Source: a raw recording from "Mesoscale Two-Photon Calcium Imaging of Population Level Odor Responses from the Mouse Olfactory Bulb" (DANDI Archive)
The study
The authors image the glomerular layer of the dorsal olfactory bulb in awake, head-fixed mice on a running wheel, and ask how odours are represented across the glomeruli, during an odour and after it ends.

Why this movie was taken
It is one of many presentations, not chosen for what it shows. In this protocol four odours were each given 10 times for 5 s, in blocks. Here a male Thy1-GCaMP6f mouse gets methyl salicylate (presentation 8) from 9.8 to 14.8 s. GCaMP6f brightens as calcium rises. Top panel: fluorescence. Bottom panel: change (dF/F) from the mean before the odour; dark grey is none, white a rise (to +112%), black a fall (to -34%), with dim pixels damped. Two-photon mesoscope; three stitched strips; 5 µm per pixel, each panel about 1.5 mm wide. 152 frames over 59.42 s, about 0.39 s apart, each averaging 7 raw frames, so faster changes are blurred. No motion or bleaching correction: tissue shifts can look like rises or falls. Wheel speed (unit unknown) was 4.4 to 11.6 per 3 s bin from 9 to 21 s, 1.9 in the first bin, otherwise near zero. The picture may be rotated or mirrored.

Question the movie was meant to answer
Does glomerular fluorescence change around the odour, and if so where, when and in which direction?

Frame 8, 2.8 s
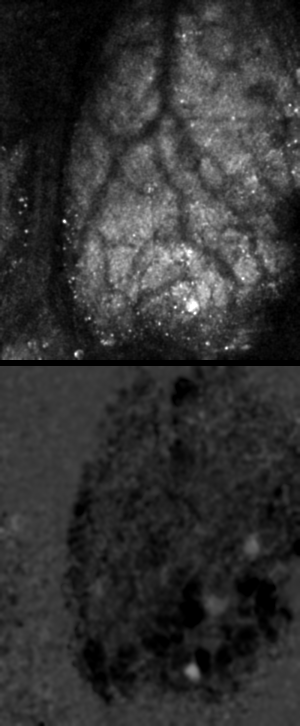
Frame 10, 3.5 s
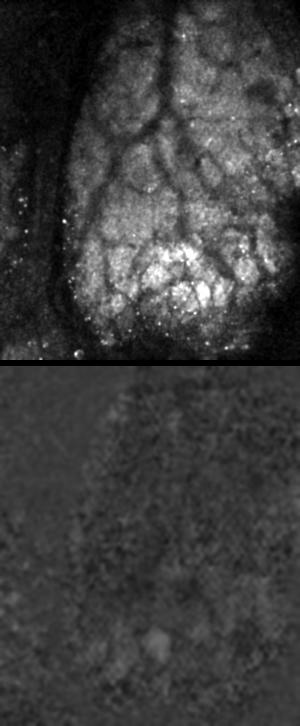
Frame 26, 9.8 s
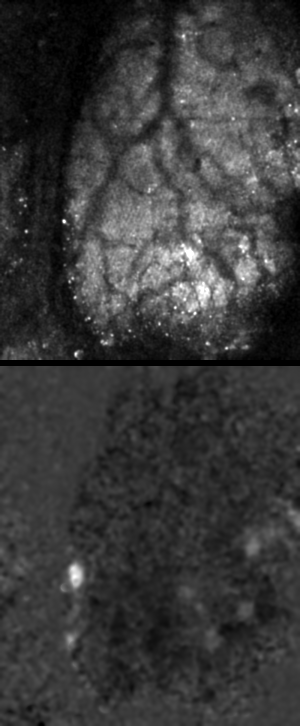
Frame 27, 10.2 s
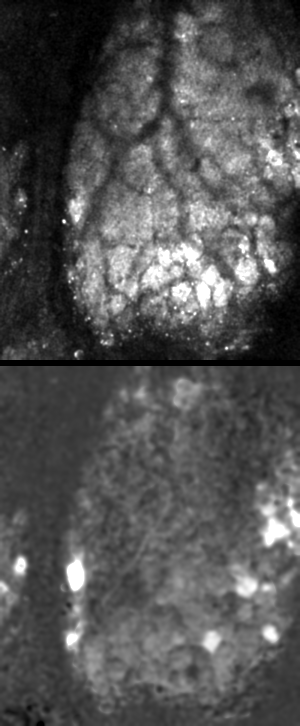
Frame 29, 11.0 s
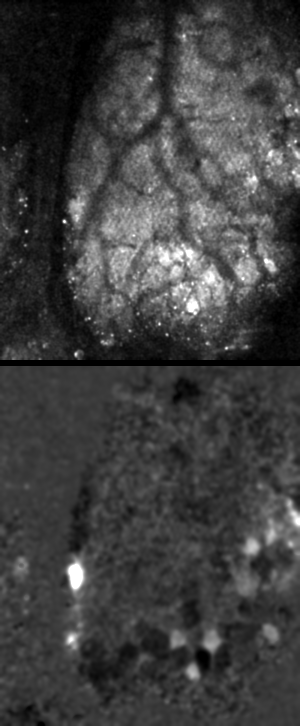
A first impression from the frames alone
Some odour-excited glomeruli move opposite to the rest of the bulb, before and during the odour. Frames: comparing positions by eye across frames, two of the three glomeruli that rise during the 2.8 s dip, before odour, appear to be two that methyl salicylate later excites out of step with the others. During odour both are strong at 11.0 s, when the bulb and the other strong responders sag. Both weaken at 11.4 s as the others return, and both strengthen again at 11.8 s as the bulb sinks. The one near the opposite margin already rises in the 9.8 s dip, stops standing out in the 10.2 s surge, and is a dark spot at 32.3 s when its neighbours overshoot. The notes treated the pre-odour rises and the odour-time mismatches as separate events. Known: glomeruli differ in the timing of their responses relative to breathing. Inference: one class may be inhibited by the shared, probably sniff-linked drive, or follow another breathing phase, so odour adds to an existing opposite rhythm. Aliased breathing or a depth change exposing different tissue could mimic this.

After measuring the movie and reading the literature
Two odour-excited glomeruli trail the bulb, not oppose it
Two small spots in a mouse's olfactory bulb that seem to brighten when the rest dims are mostly echoing the bulb's ups and downs about a third of a second late, before, during and after a smell that also excites them.

Missing or adverse first: breathing, a reference channel and the unaveraged frames were not available, so cause is untested. The other session of this mouse shows no followers (its signal is dim), and in mouse 141 the lag during odour is inconsistent.

What is seen. Two of three glomeruli that stay bright in a bulb-wide dip at 2.8 s, before odour, are at the same places as two that methyl salicylate later excites out of step with other responders. The reader was right. At frame 8 the bulb is at -0.14 and they are at +0.15 and +0.27; during odour their frame-to-frame changes run against four strong responders (r -0.65, -0.72). With the bulb removed they track each other across about 690 µm at r 0.85 before odour, 0.83 during and 0.62 after.

What does not hold. They do not oppose the bulb steadily: zero-lag correlation is about zero, neither rises in the deeper dip at 31.9 s, and the dark spot at 32.3 s was mostly already there.

What fits better. Both follow the bulb by one frame, 0.39 s, with r 0.55-0.81 in all three periods. A search of the bulb for such followers gave these 2, no leaders, and 0 in each of 12 shifted controls. The lag survives removal of shift and image-similarity proxies, although before odour those proxies are related to the signal (r -0.52). Slow decay does not reproduce it. Frame averaging could create apparent lags, but simulated irregular breathing with the 0.13 s awake latency spread does not; about 0.2-0.3 s or more is needed. Strictly regular breathing was not simulated. This fits the reader's second option, another phase, better than inhibition, but does not show that breathing is the drive.

Repeats. 2 of 5 other movies, both of one mouse, hold 4 and 1 examined followers; 3 of 5 hold none. All 7 patches are in the top 10% of odour-excited sites and rank high among sites of similar fluctuation. The reverse fails: at most 9% of the strongest responders are late. One follower shows no lag preference in half its post period.

Literature. Nearest opened paper, PMC8059884, already shows glomerulus-specific inhalation latency in awake mice, with a smaller spread. The source passages read do not discuss lag. What is left is a resting lag, here kept under odour, in a few odour-excited glomeruli. Iwata 2017, unopened, may already cover part. The test is lag analysis of the deposited unaveraged traces over all presentations, then breathing records.

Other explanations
1. Inhibition by the shared drive (reader's first option). For: rises at frames 8 and 29 while others fall. Against: lag-0 near 0, lag-1 strongly positive, no rise in the deepest dip. Not tested by blocking inhibition. About 10% as main account; delayed release could still generate the lag.
2. Frame averaging and aliasing. For: each frame averages 7 raw frames and breathing was not recorded. Against: with irregular breathing (intervals 0.18-0.6 s), the simulation does not turn 0.13 s into an apparent one-frame lag. Strictly regular breathing was not simulated. About 15%.
3. Depth or lateral motion. Shift at most 0.55 px. Pre-odour A+C residual vs image similarity r -0.52, puncta -0.32, dy -0.34, which favours some contribution; but the lag survives regressing out similarity and shift. No reference channel. About 5%.
4. Slow decay only: about 5%.
5. Chance overlap: 0 of 12 shifted controls in each of the three positive movies: very unlikely.

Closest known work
Nearest opened: PMC8059884 (passages). Same: glomerulus-specific latency after inhalation in mitral/tufted tufts, including awake mice, and spontaneous transients. Differs: latencies measured for odour against recorded inhalation, awake range 127 ms, no test in the passages read of lag without odour.
PMC6597857 (passages): diverse inhalation-linked timing by cell type, some cells suppressed by clean air; artificial inhalation.
PMC3610170 (passages): sniff-linked bulb-wide fluctuation in awake mitral/tufted signals; no delayed glomeruli in passages read.
PMC13116878 (passages): stable uneven basal glomerular activity; a level, not timing.
Iwata 2017 Neuron: not opened and not found by search; its title (airflow-based phase coding) makes it a lead that may already hold the no-odour part.
Left as new, if real: the same glomeruli showing a resting lag and, in this movie, the same lag under odour.

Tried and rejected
Stable anticorrelation with the bulb (lag-0 near 0). B as a third member (lag-0 r 0.46-0.78). 31.9 s dip as another instance (E and F rise). Frame 83 as an event. Lag-0 or shift-driven motion account. Low-pass decay. Known awake latency spread plus averaging. A rule that odour-responsive sites are late: spatial r -0.08, -0.03, 0.28; 4-9% of strongest responders late against about 0-1% of sites. Excitation explained by larger fluctuations alone: against about 60 sites of similar fluctuation the seven still rank 0.90-1.00 in odour response, though they are all high-fluctuation sites (0.81-0.96). Unreproduced pre-only followers: 10 of 14 in rec_16120028, 1 of 2 in rec_16120030, all 25, 3 and 5 in the three negative movies. Candidate y in rec_16120030 (r 0.30, null 0.32).

